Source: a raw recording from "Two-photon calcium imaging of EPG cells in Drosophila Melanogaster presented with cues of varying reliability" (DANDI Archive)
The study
The authors image EPG (head-direction, or compass) neurons in walking Drosophila and ask how the reliability of cues shapes the head-direction signal, and how cues are combined and learned.

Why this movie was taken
It is one of many recordings across flies and cue conditions, not chosen for what it shows. A head-fixed adult female (fly 47, 60D05/GCaMP7f) walks on an air-supported ball with a bright stripe and wind together, both in closed loop (moving with her own turns). EPG axons tile the protocerebral bridge, which runs across the frame; each half maps the full circle of directions. GCaMP7f brightens with calcium, a proxy for activity. Top: fluorescence, mean of 12 planes, so depth is lost. Bottom: rise above each pixel's 20th percentile in the clip, more smoothed; leftover brain movement also shows, and steady signal is removed. The 183 frames span 0 to 59.48 s, about 0.33 s apart, each averaging 3 volumes. Motion-corrected in plane; possibly mirrored; scale not recorded. Heading, sampled every 1.5 s (cumulative degrees): variable turning to 141 by 15 s; still until 27 s; 191 at 34.5 s; 216 at 40.5 s; back to -22 by 46.5 s; still until 52.5 s; 18 at 55.5 s; -3 at 58.5 s.

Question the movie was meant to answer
How is EPG activity distributed along the bridge over time, and how, if at all, does it relate to the fly's turning when both cues are present?

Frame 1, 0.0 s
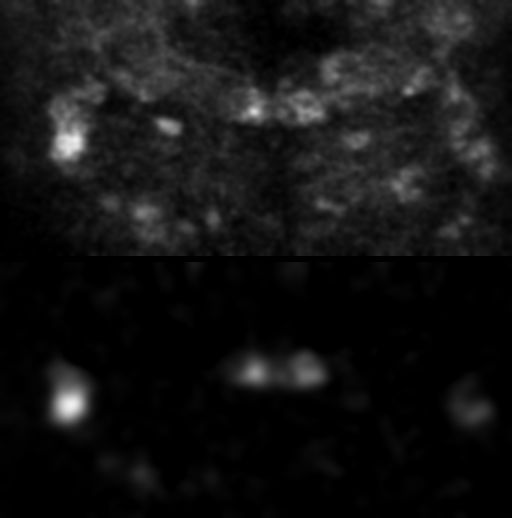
EPG neurons are the fly's compass cells: each takes input in one wedge of the ellipsoid body and sends an axon to a glomerulus of the protocerebral bridge, the arched neuropil seen here. In other work, recurrent excitation, partly through PEN neurons, and broad inhibition, partly through Delta7 cells, keep one group of EPGs active as a "bump". Turning signals shift the bump, while visual and wind inputs relayed by ring neurons anchor it to the surroundings. Because each half of the bridge maps the whole circle, one heading normally gives two bumps, and they should move together as she turns. With stripe and wind both tied to her turning, this recording asks how closely they follow it.

The compass is already active. GCaMP7f is raised at the two inner ends flanking the midline and at both outer ends, strongest at one outer end and weakest at the opposite one, while the glomeruli between are quiet. Inner and outer ends represent neighbouring directions, so these four patches are probably one bump per half split across the map's edge, not four headings. The unequal ends may reflect uneven expression or sampling. Spots below the bridge mostly fade in the change view, so their signal is largely steady. A single frame cannot show coupling to turning.

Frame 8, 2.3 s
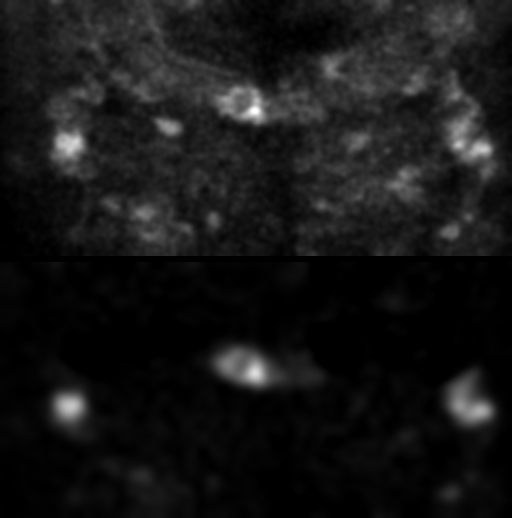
The compass bump is shifting, and both copies move the same way along the bridge. In the half whose outer end began strongest, EPG activity fades from the shoulder just inside that end, then weakens at the tip, while the inner glomerulus brightens and widens away from the midline. In the other half, the inner end fades as the outer tip brightens and activity extends inward from it. Each loss at one end paired with a gain at the other supports one bump per half crossing the map's edge.

Little changes until 1.0 s; most of the shift, near 30 degrees of the map, comes by 1.6 s, then it continues more slowly. Her heading has risen 13 degrees by 1.5 s and is climbing steeply toward 97 at 3.0 s, so this is the start of a turn, and PEN input is the probable drive, with stripe and wind confirming the new direction. GCaMP7f decay may leave a trailing signal. The outer end that began weak is now strong, so bump position, more than uneven expression, explains its weakness.

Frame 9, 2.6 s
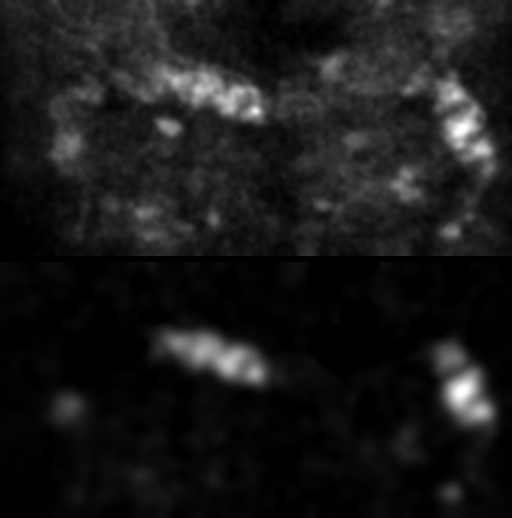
The compass bump makes another quick step in the same direction, and each half of the bridge now holds mainly one bump, with only its trailing edge still at the map's edge. In the half whose outer end began strongest, EPG activity spreads from the inner glomerulus outward into about two neighbours, while the outer tip loses most of its signal. In the other half, activity climbs from the outer tip toward the shoulder, and the faint remainder beside the midline disappears. This matched movement strengthens the reading of one heading shown twice.

The change takes a single 0.33 s step and covers about one glomerulus, so the slow phase noted earlier has given way to a fast one. Her heading rises from 13 to 97 degrees between 1.5 and 3.0 s, so a turn acting through PEN neurons is the likely drive, and rising heading goes with movement in this direction, called forward from here on. The inner glomerulus stays bright as its neighbours switch on, so the bump looks broad; slow GCaMP7f decay and averaging over three volumes could produce this without a wider set of EPGs firing at once.

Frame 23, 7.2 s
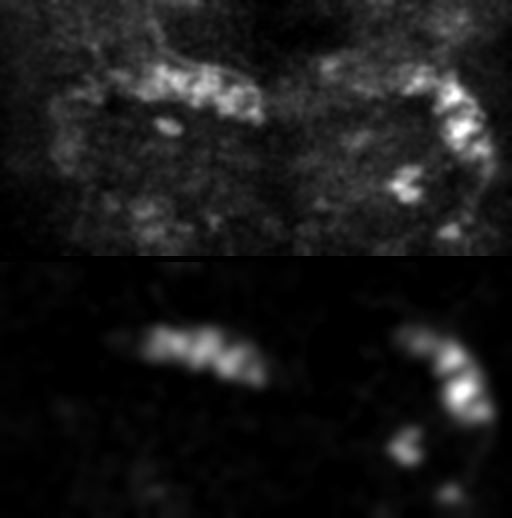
The compass bump has almost settled: after one more small step by 2.9 s, the same EPG groups stay active for about four seconds. Her heading reads 97 degrees at 3.0 s and 83 at both 4.5 and 6.0 s, so the pause in the bump matches a pause in her turning. The shoulder glomerulus in the half with the outer bump brightens strongly, its inward neighbour joins faintly, and the leftover signal at the other half's outer tip fades away. The brightest glomerulus in the outer bump does not change.

EPG activity dims by about a quarter in both halves up to 6.5 s and recovers at 7.2 s. Recurrent excitation and cue input probably hold the bump here, with less drive while she is not turning.

The trailing glomeruli stay bright for too long to be GCaMP7f decay alone, so the decay explanation I offered for the breadth at 2.6 s now looks insufficient; several neighbouring EPG groups are probably active together.

A C-shaped spot below the bridge brightens over about 1.5 s after the second glomerulus from that outer tip comes on, then stays bright while the shoulder loses nearly half its signal, so it is not steady signal and does not follow the shoulder. It may be the cell body or neurite of an EPG neuron serving that second glomerulus, but its identity is unconfirmed.

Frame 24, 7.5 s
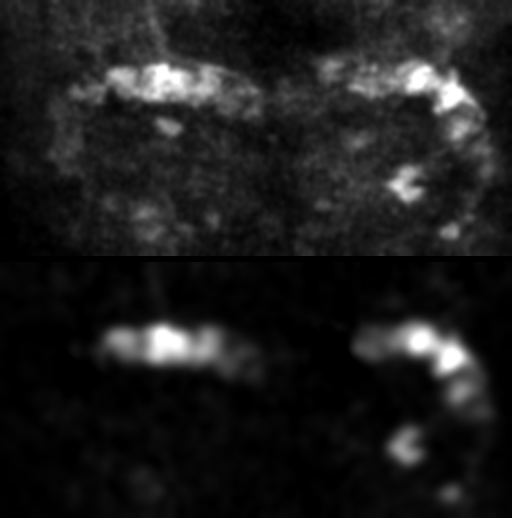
After holding for about four seconds, the compass bump jumps about one glomerulus within a single 0.33 s step, in the same direction as before and in both halves together. In the half with the outer bump, the glomerulus that stayed brightest throughout the hold drops sharply, the shoulder and its inward neighbour become the new peak, and the next group inward starts to join. In the other half, EPG activity beside the midline fades while a more outward glomerulus switches on.

With roughly eight EPG glomeruli per half, one step is about 45 degrees. Her heading rises from 83 degrees at 6.0 s to 173 at 7.5 s, so a brisk turn relayed by PEN neurons is the likely cause, and the bump has so far covered only about half of that rise; it may be lagging, through calcium kinetics and averaging.

The trailing glomeruli dim within one frame, which supports the view that decay alone did not sustain the broad bump. The C-shaped spot stays bright although its likely glomerulus has just lost half its signal, as expected if it clears calcium more slowly.

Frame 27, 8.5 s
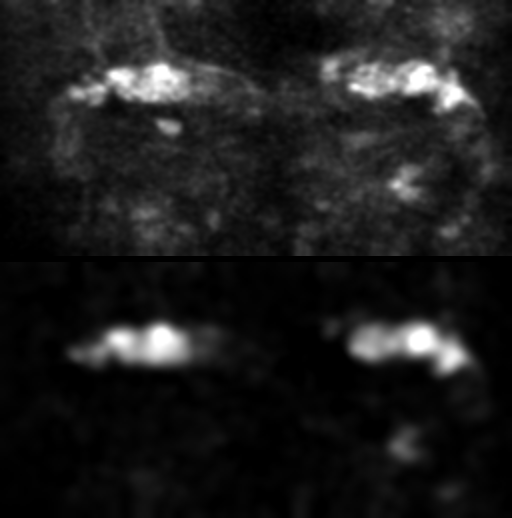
The compass bump keeps moving the same way after its jump, but it now slides rather than steps, shifting by less than one glomerulus in a second. In the half with the shoulder bump, the trailing EPG group nearest the tip has mostly gone quiet by 7.8 s. The next group inward brightens steadily through 8.5 s, while the shoulder glomerulus dims slightly and its inward neighbour is now the clear peak. In the other half, activity toward the midline fades as groups farther out join, so the two copies still move together.

This slide is not explained by a net turn the same way: her heading is 173 degrees at 7.5 s and has fallen to 129 by 9.0 s. The bump may be catching up late with the rise before 7.5 s, she may have turned further before turning back, or the cues may be pulling it to their own anchor; heading samples 1.5 s apart do not separate these. Inhibition, probably through Delta7 cells, may help silence the groups left behind, and GCaMP7f kinetics smooth the change.

The C-shaped spot now dims gradually, lagging the trailing glomerulus. If it is an EPG cell body, slower calcium clearance could explain the delay, but this remains a guess.

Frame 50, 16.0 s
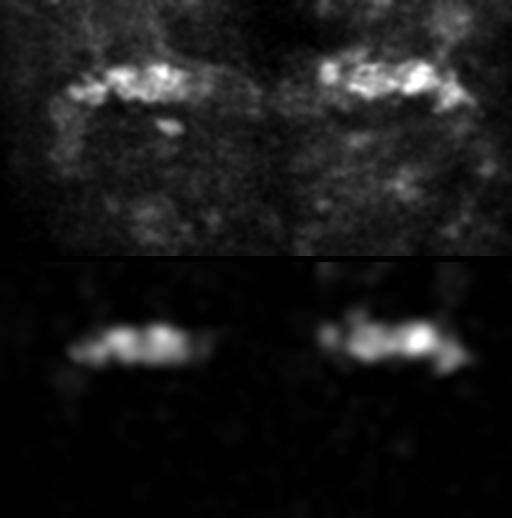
The compass bump now holds its place for more than seven seconds: in both halves the core EPG groups stay active, and the slide slows to a drift of a fraction of a glomerulus. In the half with the shoulder bump, the peak glomerulus does not change, but the trailing shoulder dims gradually and a small patch nearer the midline joins, fluctuating as it does. In the other half, the group nearer the midline loses its lead, so it and its outward neighbour become nearly equal. Both shifts continue the earlier direction.

Her heading stays between 129 and 141 degrees from 9 s on, so the bump is steady because her net turning is small. A forward nudge of roughly 10 degrees with renewed brightening at 14.4 s falls where heading rises from 133 at 13.5 s to 141 at 15 s. Otherwise EPG activity declines, and by 16.0 s it is down by about a quarter from its 9 s level. Recurrent excitation probably sustains the activity, with stripe and wind holding it in place.

The C-shaped spot fades over about three to four seconds, far slower than the trailing glomerulus. This fits slow calcium clearance in a cell body, though its identity remains unconfirmed.

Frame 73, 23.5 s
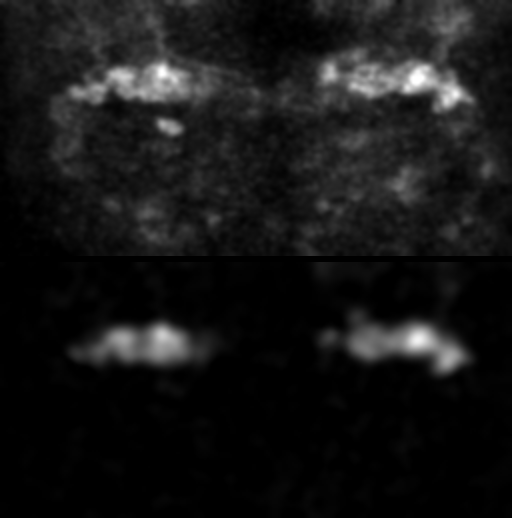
The compass stays active while the fly stands still: the same EPG groups hold the bump in both halves of the bridge for another 7.5 s. She does not turn during this time, so this sustained signal reports a direction rather than the act of turning. It far outlasts GCaMP7f decay, so these EPGs must keep firing. Recurrent excitation could sustain them, but the stationary stripe and wind could also supply steady drive; this recording cannot separate the two.

The held bump dims by about a fifth, mostly in the first three seconds, then levels off. In other work EPG bumps are stronger during faster turns [PMC5440168], so weaker drive at rest is a likely reason.

Within the held bump the balance tips slightly back. In the half with the shoulder bump, the small patch nearer the midline dims unevenly and the shoulder strengthens a little, while the peak stays put. In the other half, the outward group dims slightly, so its neighbour nearer the midline regains the lead. Both changes oppose the earlier drift but amount to only about 10 degrees, little more than frame-to-frame fluctuation, so they probably reflect slow settling or noise within the ring rather than a turn.

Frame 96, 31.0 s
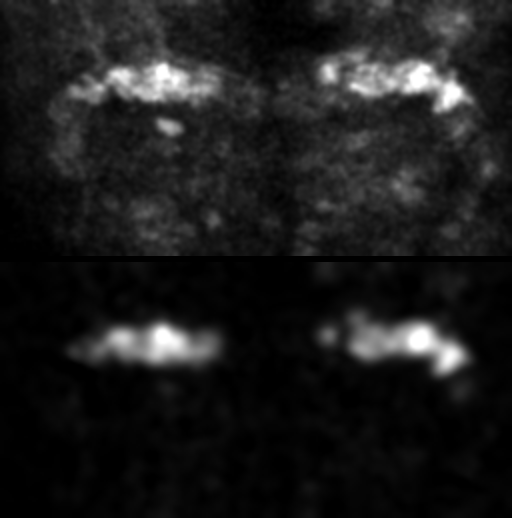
The compass bump holds while the fly stands still, then strengthens and follows a small turn out and back once she begins moving. Up to about 28 s the same EPG groups stay active with only flicker. By 29.1 s the peaks in both halves are brighter by roughly a third. By 30.4 s both copies lean slightly forward: in the shoulder half the shoulder dims and the groups on its midline side gain, while in the other half the outer groups gain. By 31.0 s this is reversed. The shoulder has brightened clearly, with faint signal reaching toward the tip, while in the other half the group on the midline side of the peak has switched on and the outermost edge has dimmed. The backward shift is about 25 degrees, less than one glomerulus.

Her heading is still until 27 s, reaches 163 degrees at 30.0 s and has fallen to 132 by 31.5 s, so forward movement goes with rising heading and backward movement with falling heading, probably through PEN input. In other work, EPG bumps are stronger during faster turns [PMC5440168], which could explain the brighter peaks.

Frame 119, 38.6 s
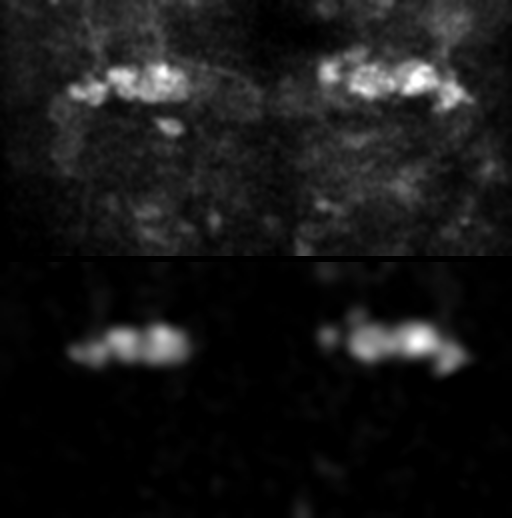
The compass bump reverses its brief backward lean and then holds nearly still. By 32.4 s, in the half with the shoulder bump, the shoulder EPGs have dimmed while the groups on their midline side strengthen. In the other half, the midline-side group that had just switched on is nearly silent again, and the groups farther out gain. Both copies therefore return in the direction of the early shifts, by about 30 degrees. From 33.7 s the same groups stay active, with slight dimming after 34.6 s.

The excursion follows her turning: heading is 132 degrees at 31.5 s and rises to 173 at 33.0 s and 191 at 34.5 s, so PEN input during a turn back is the likely drive. Heading then stays at 188 to 189, as does the bump. Yet the bump holds less than about 10 degrees from where it held at 142, although heading is now nearly 50 degrees higher. This is too long a hold for lag alone, so either the compass has low gain over these directions or its offset from heading has changed.

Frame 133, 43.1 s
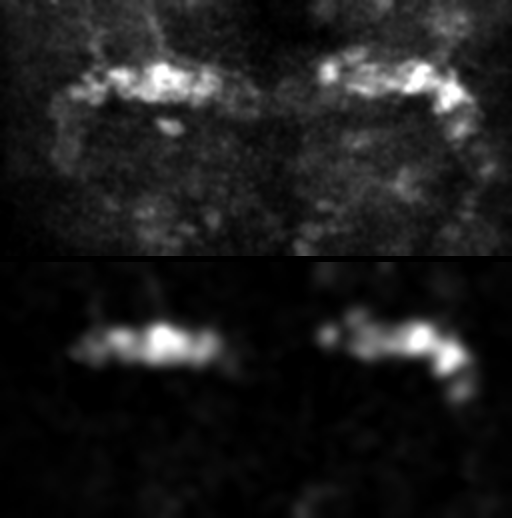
The compass bump now moves backward, against the direction of its early shifts, as the fly's heading begins a large fall from 216 degrees at 40.5 s to 171 at 42.0 s and 80 at 43.5 s. First it leans slightly forward, by nearly 20 degrees, as heading rises from 189 at 39.0 s to 216. By 40.9 s, in the half with the shoulder bump, EPG activity weakens toward the shoulder and strengthens toward the midline, and in the other half the outer group leads. The motion then reverses slowly at 41.5 s and clearly by 42.5 s. By 43.1 s the shoulder is strong with signal extending toward the tip, and in the other half a group on the midline side has switched on.

PEN input during this turn probably drives the shift. Its sign fits the earlier pairing of rising heading with forward and falling heading with backward movement. The bump trails the turn: it has moved back only about 45 degrees by 43.1 s. The leading edges have advanced about one glomerulus, but the former groups persist, so the bump is wider and brighter; GCaMP7f decay or turning-related gain may contribute.

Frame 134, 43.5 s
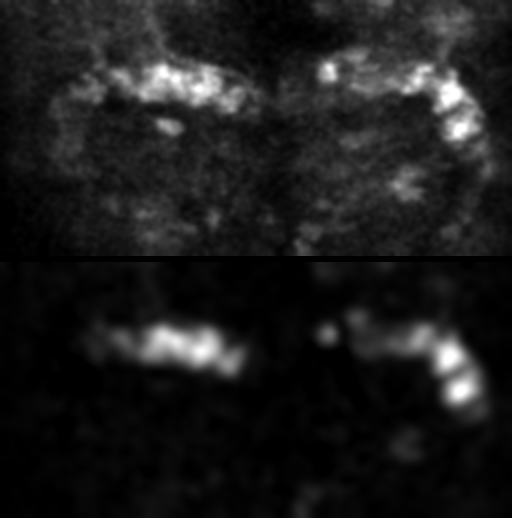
The compass bump takes a fast backward step of a little under one glomerulus within one 0.33 s frame, in both halves together. In the half with the shoulder bump, the former peak EPG group inward of the shoulder dims sharply, while the group on the tip side rises from faint to match the shoulder. In the other half, the outer groups dim, the peak moves toward the midline and a further group there switches on. Trailing loss now accompanies leading gain, so this is displacement, not just broadening or gain.

Her heading falls from 171 to 80 degrees between 42.0 and 43.5 s, about 60 degrees per second on average, so a step near 35 degrees in one frame suggests a brief, faster turn relayed by PEN neurons, or a bump catching up with one; the heading samples cannot separate these.

The small patches nearest the midline in the shoulder half barely dim, so they follow the bump loosely.

The C-shaped spot brightens as the tip-side group, the second from the tip, switches on, as it did at 3.3 s.

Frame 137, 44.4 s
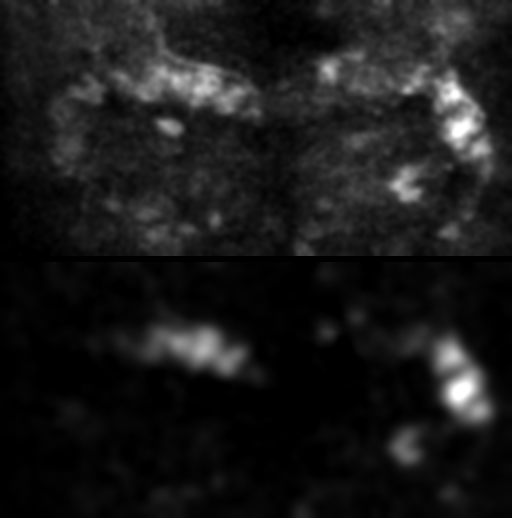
The compass bump keeps moving backward, but the fast step gives way to a slide of less than one glomerulus over about 0.9 s. In the half with the shoulder bump, the shoulder EPG group dims steadily, its inward neighbour fades, and the next group toward the tip brightens frame by frame, while the tip-side group becomes the clear peak. In the other half, the outer groups dim and activity moves toward the midline, where a faint new edge appears. A step then a slide also occurred at 7.5 to 8.5 s, in the opposite direction. Her heading is still falling, from 80 degrees at 43.5 s to 33 at 45.0 s but more slowly than before, so a continuing, slower turn through PEN neurons fits, though GCaMP7f kinetics could smooth a brief one.

The half nearing the midline dims overall while the other stays bright, perhaps because expression or sampling differs between glomeruli.

The patches nearest the midline in the shoulder half now fade, so they lag the bump rather than ignoring it. The C-shaped spot keeps brightening after the tip-side group has levelled off, as expected if it belongs to that group and handles calcium more slowly.

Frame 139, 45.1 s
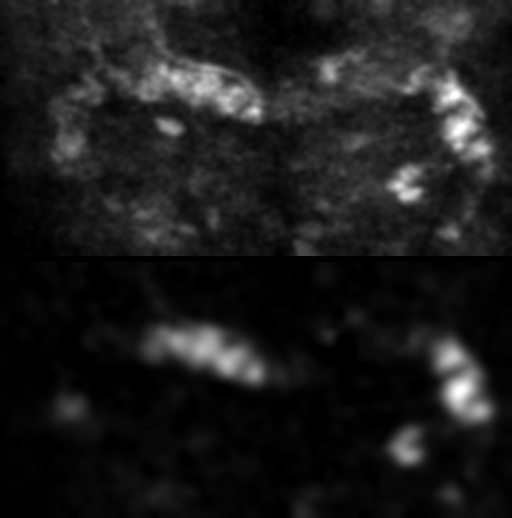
The compass bump keeps moving backward and reaches the edge of the map in one half of the bridge. Little changes until 44.8 s. By 45.1 s, in the half nearing the midline, the innermost EPG glomerulus has switched on and a patch has appeared at the same half's outer tip, while the far trailing edge fades. This is the early crossing in reverse: that tip was the strongest end at 0 s. It supports inner and outer ends representing neighbouring directions.

In the other half, the group inward of the shoulder fades, the peak dims slightly and the group nearest the tip strengthens a little, so the copies still match in direction. The older groups largely persist, so the leading edges advance more than the peaks. PEN input during her falling heading, now 33 degrees, remains the likely drive.

The inner groups have brightened, so the dimming I noted in that half was partly transient. The C-shaped spot brightens further although the second group from the tip is no longer gaining, which fits a slow calcium response to that group.

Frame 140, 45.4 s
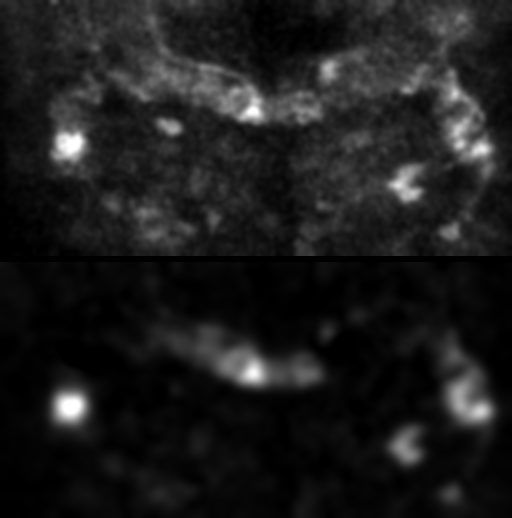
The compass bump takes another fast backward step, and both copies now straddle the map's edge. Within one 0.33 s frame, in the half nearing the midline, the outer EPG groups dim sharply while the innermost glomerulus becomes that end's peak and the outer tip jumps from faint to very bright. In the other half, the shoulder fades, the former peak weakens, the group nearest the tip takes the lead, and the glomerulus beside the midline switches on. Trailing loss again accompanies leading gain, so this is displacement, of about one glomerulus, probably driven by PEN input during a brisk part of her falling heading.

Activity at both inner and both outer ends recalls the 0 s pattern. It supports my reading of those four patches as one split bump per half, and suggests the compass is nearing its starting direction as her cumulative heading falls from 33 degrees at 45.0 s toward -22.

The C-shaped spot barely dims although the second group from the tip loses about two fifths of its signal, again a slow response rather than a switch to the tipmost group.

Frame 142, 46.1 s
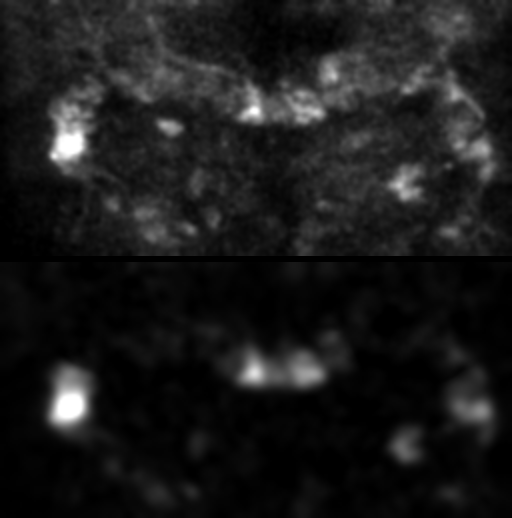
The compass bump keeps moving backward, now as a slide rather than a step, and its weight passes over the map's edge. In the half where the outer tip lit up at 45.1 s, the trailing EPG groups away from the midline are nearly silent by 45.8 s, leaving a narrow inner patch, while the very bright tip spreads into its shoulder-side neighbour, faintly at 45.8 s and clearly by 46.1 s. In the other half, the outer end dims steadily, the glomerulus beside the midline brightens, and the next group outward joins faintly. The copies therefore still match.

Continued PEN input during her falling heading is the likely drive, with inhibition helping to quiet the trailing groups. The pattern, including its unequal outer ends, now closely resembles that at 0 s. Her cumulative heading began at 0 and is -22 degrees at 46.5 s, so after an excursion of more than 200 degrees the compass returns to about the same place for about the same direction, as expected if the cues keep it anchored.

The C-shaped spot begins to dim, more slowly than the second glomerulus from the nearby tip, which is already faint.

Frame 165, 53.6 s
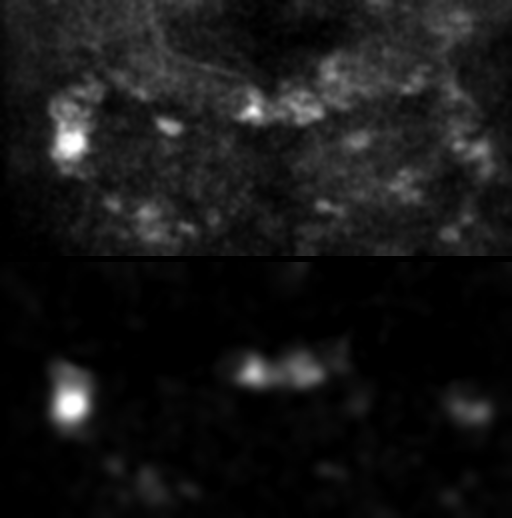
The compass bump holds at the map's edge while the fly stands still, its second long hold in this recording. For 7.5 s the same EPG groups stay active at both inner ends and both outer tips, and the brightest tip keeps its lead. The last trailing signal toward the opposite shoulder fades by 48.7 s and that outer end dims slowly to about 51 s, so the bump settles slightly further backward. Activity falls by roughly a third overall, as it also faded during the earlier standstill, so the bump weakens at rest without losing its place. The faint group beside the midline fluctuates and then fades.

At the earlier standstill, near 141 degrees, the bump sat well away from this edge; near -24 it sits across it. Sustained activity therefore depends on direction, not just on being still, whether recurrent excitation or steady cues maintain it. The small rise in heading after 52.5 s produces no clear shift yet.

The C-shaped spot fades over about five seconds while the nearby outer end stays active, so it does not follow the tipmost group. It matches the second group from that tip, now silent, with slow calcium clearance.

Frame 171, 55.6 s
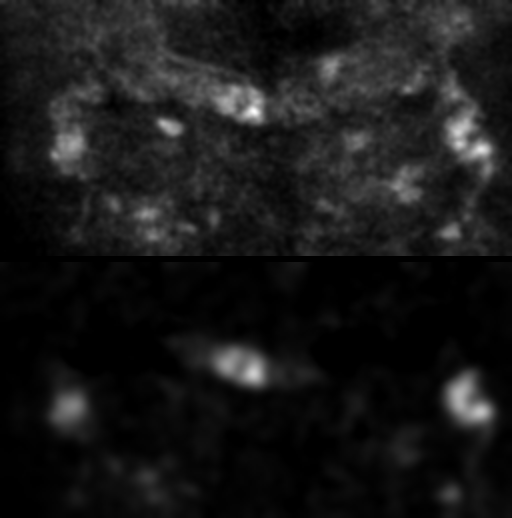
The compass bump leaves the map's edge and moves forward again, in both halves together, as her heading rises from -24 degrees at 52.5 s to -7 at 54.0 s and 18 at 55.5 s. The move comes in two parts. By 54.3 s the shoulder-side extension of the brightest tip has faded, the inner glomerulus of that half has strengthened, and in the other half the inner end has dimmed as the outer tip nearly doubles, a shift of about 20 degrees. After a slight slip back by 54.9 s, the main step follows. By 55.2 s the brightest tip dims sharply while the inner EPGs of the same half spread away from the midline; in the other half, the inner end dims as the outer tip brightens toward the shoulder. All four changes continue by 55.6 s.

This repeats the opening forward shift and strengthens the link between rising heading and forward movement. The displacement, about one glomerulus since 53.6 s, is about what the turn predicts. PEN input is the likely drive.

The C-shaped spot begins to brighten as the second group from the nearby tip switches on, supporting that pairing.

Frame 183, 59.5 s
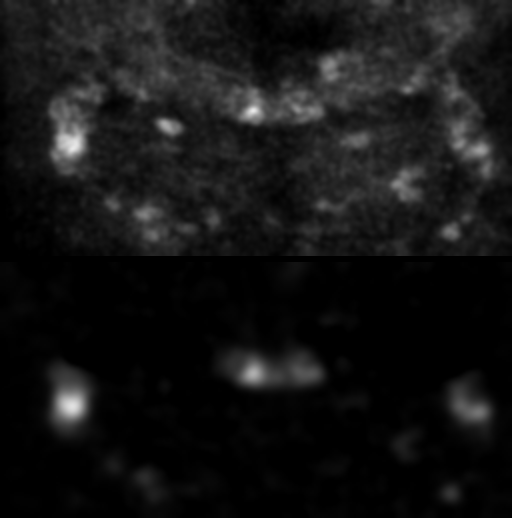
The compass bump quickly reverses and returns to the map's edge, in both halves together, undoing most of the forward excursion at 55.2 to 55.6 s. By 55.9 s it is about halfway, and by 56.2 s, in the half with the brightest tip, EPG activity has withdrawn from the outward neighbours of the inner glomerulus as the tip regains its strength and extends toward the shoulder. In the other half, the outer end dims and the glomerulus beside the midline switches on. The same groups then stay active to the end, dimming slowly.

Her heading falls from 18 degrees at 55.5 s to -3 at 57.0 s and stays there, so backward movement again accompanies falling heading. PEN input during a brief counter-turn is the likely drive. The bump settles about 15 degrees forward of its standstill place, in step with a heading about 20 degrees higher, so near this direction the compass keeps even a small difference.

The C-shaped spot peaks with the excursion and then slips back, a small response because the second group from the tip was active only briefly.

